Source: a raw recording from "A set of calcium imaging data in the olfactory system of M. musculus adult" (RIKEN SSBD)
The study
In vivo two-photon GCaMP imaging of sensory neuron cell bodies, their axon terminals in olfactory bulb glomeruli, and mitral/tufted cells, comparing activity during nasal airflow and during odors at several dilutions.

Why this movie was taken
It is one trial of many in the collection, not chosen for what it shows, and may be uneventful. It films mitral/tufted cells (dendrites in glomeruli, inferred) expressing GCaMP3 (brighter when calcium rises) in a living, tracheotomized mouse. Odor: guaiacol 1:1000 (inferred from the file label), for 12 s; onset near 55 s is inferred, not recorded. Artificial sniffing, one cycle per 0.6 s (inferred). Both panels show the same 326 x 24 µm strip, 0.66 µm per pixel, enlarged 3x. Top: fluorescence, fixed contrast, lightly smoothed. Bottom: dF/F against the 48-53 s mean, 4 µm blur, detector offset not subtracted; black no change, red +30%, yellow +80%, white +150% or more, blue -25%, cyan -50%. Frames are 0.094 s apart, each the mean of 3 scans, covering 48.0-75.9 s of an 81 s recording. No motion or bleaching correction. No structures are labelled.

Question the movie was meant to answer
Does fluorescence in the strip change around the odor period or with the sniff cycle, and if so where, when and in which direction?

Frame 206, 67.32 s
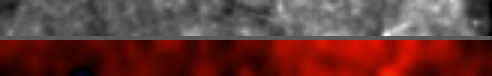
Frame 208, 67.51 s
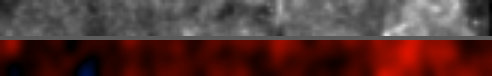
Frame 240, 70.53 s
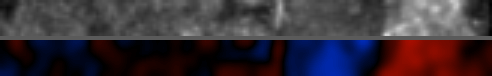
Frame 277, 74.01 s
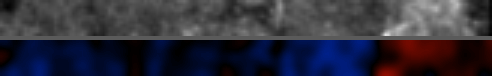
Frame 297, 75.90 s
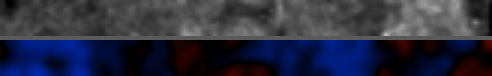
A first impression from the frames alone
The most strongly driven glomerulus falls below its pre-odor level after odor and nearly loses its airflow rhythm. After about 20 bursts, the first responder's tufts sink 7-12% below their mean, deepest in the centre, and stay there for about 8 s to the end of the film. Their sniff ripple falls to about 1%, from 3-4% before odor, while the far-end and brightest glomeruli keep cycling. A passive 10% dimming (blood absorption, pH, bleaching) would scale the ripple by about 10%, not by two thirds, so the transfer of airflow drive has probably weakened in this glomerulus. Adapted axons losing tonic and airflow-evoked release would explain both changes. Local inhibition or an after-hyperpolarization of sister cells would also fit. If input is the cause, odor and airflow responses share a transduction step that adapts together. The earlier summary reports the drop in all four trials.

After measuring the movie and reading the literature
Strong smell briefly mutes a glomerulus's airflow rhythm
After 12 seconds of a smell, the patch of mouse smell-brain wiring that answered most strongly fell below its resting signal and lost about two thirds of its small clean-air rhythm for at least 8 seconds, in all four trials filmed at this one site.

Mitral and tufted cells gather input from one type of sensory neuron inside a round glomerulus. Air moving through the nose, even without odor, makes many glomeruli flicker with each sniff. This film shows what a strong odor leaves behind.

What is untested comes first: sensory input was not imaged, and there is no no-odor, dilution or calcium-insensitive control. The cause stays open.

What is seen: in 4 of 4 trials, the glomerulus that answers guaiacol first and most strongly (G1) drops below its pre-odor level by about 67.7 s and stays 8-10% low to the end of the film, at least 8 s. Its clean-air ripple falls to 31-38% of its earlier size, against 77-90% in the far-end and brightest glomeruli. This is one glomerulus in one animal. Ripple also weakens in the middle regions B and C, without a comparable fall in level, and in a bright process on G1's border (V), which ends about 5% low. A small residual ripple in G1 remains possible: it vanishes against one background choice but exceeds the null in 5 of 8 comparisons with others.

Artefacts are poor explanations. Dimming alone would leave about 90% of the ripple. Motion is about 0.2 um and uniform along the strip. Averaging and blur act equally before and after. A dark spot beside G1 does dim by 7-10%, so a minor blood or drift component is possible. Indicator nonlinearity may exaggerate the ripple loss.

Level and ripple look linked. Parts of G1 that lose more ripple dim more in 4 of 4 trials, also after allowing for resting brightness. If steady sniffing holds up the resting signal, the lost ripple predicts a fall of 12-16% in linear gray units; 15-19% is seen. But that rule fails in both other regions tried, B and C, and underpredicts G1's centre.

Adapted sensory input is my leading account, at about even odds. The nearest paper opened, PMC4585128, shows odor habituation of M/T glomerular responses that is peripheral and lasts minutes. Basal glomerular calcium is partly airflow-driven (PMC13116878). Inhibition from the brightest neighbour is unlikely, since it decays while G1 stays down. Slow inhibition or after-hyperpolarization within G1 fits the correlations equally well.

What is left as new is narrow: after odor, clean-air rhythm and resting level fall together in the odor-driven glomerulus. I did not find this in the passages read. The likely source paper could not be read, and its Figure 5 or S5 may plot these trials. Imaging axon calcium or glutamate there, across dilutions, would decide between input and inhibition.

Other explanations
(a) Slow inhibition within G1, presynaptic inhibition, or after-hyperpolarization of the sister cells (about 0.3). For: border-limited, tuft-wide; V, a bright process at G1's edge, stays raised after odor. Against: V is near baseline by 70-71 s while G1 stays down to 76 s. It explains checks as well as input loss does.
(b) Lateral inhibition from G2 (about 0.05). Against: G2 decays from about +30% to +2-10% while G1 hardly recovers.
(c) Passive dimming: blood, pH, bleaching (about 0.05 as sole cause). Against: predicts ripple ratio 0.90-0.92, measured 0.31-0.38; B and C hold level. For a minor share: a dark blob beside G1 is 7-10% dimmer late in the trial, and F0 in the other trials is 3-4% lower than in main.
(d) Motion or focus (about 0.03). A shift of about 1 enlarged px (0.2 um), uniform along the strip, does appear after odor; sniff-locked shift is at most about 0.3 enlarged px. Too small for a border-limited drop; axial focus was judged only from retained structure.
(e) Weaker nasal flow. It may explain the 10-23% loss in A and G2, but not G1's 62-69%.
(f) GCaMP3 nonlinearity at lower calcium: could exaggerate the ripple loss (about 0.05 as main cause of it); not excluded, and could not be tested here.

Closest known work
NEAREST: PMC4585128 (opened). 30 s of odor reduces later M/T glomerular odor responses for minutes while nerve stimulation still works, so adaptation is peripheral. Same: post-odor weakening in driven glomeruli. Left as new: the weakened response here is to clean airflow, with a below-baseline level. The passages read do not report that.
PMC8059884 (opened): suppressive M/T calcium goes with glutamate below baseline. Differs: the passages read do not treat a lasting loss of airflow rhythm.
PMC13116878 (opened): basal glomerular calcium is partly airflow-driven; nostril plugging lowers it. Differs: not caused by prior odor.
PMC7378796 (opened): sniff-locking of sensory and M/T cells; post-odor loss not found in the passages read.
PMC3610170 (opened): habituating M/T glomerular responses; post-odor ripple not found in the passages read.
PMC6397952 (opened), PMC6597857 (opened): concentration-step responses; air-linked suppression. Not found there in the passages read.
PMC3578271 (opened): OFF and inhibited juxtaglomerular cells, relevant to V.
Connelly 2015 (odorant receptors underlie mechanosensitivity): seen only as a citation.

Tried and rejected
Rejected as sole causes: saturation and repeated frames (at most 0.04% saturated, none repeated); motion (a check failed on a library error); detector offset (gray panel agrees); noise (off-frequency nulls); passive scaling and G2-driven inhibition.
PROCESSING: averaging 3 scans and the 4 um blur act alike before and after odor and cannot reduce one glomerulus's ripple. The blur mixes signal across borders and may supply part of G1's residual. Fixed 48-53 s normalisation cannot create a change of ripple within a trial. No motion correction: see a check. The excerpt ends at 75.9 s, so recovery is unseen and duration is a lower limit.
Withdrawn: that G1's own ripple is fully gone (5 of 8 comparisons against). Last search returned nothing; limit reached.

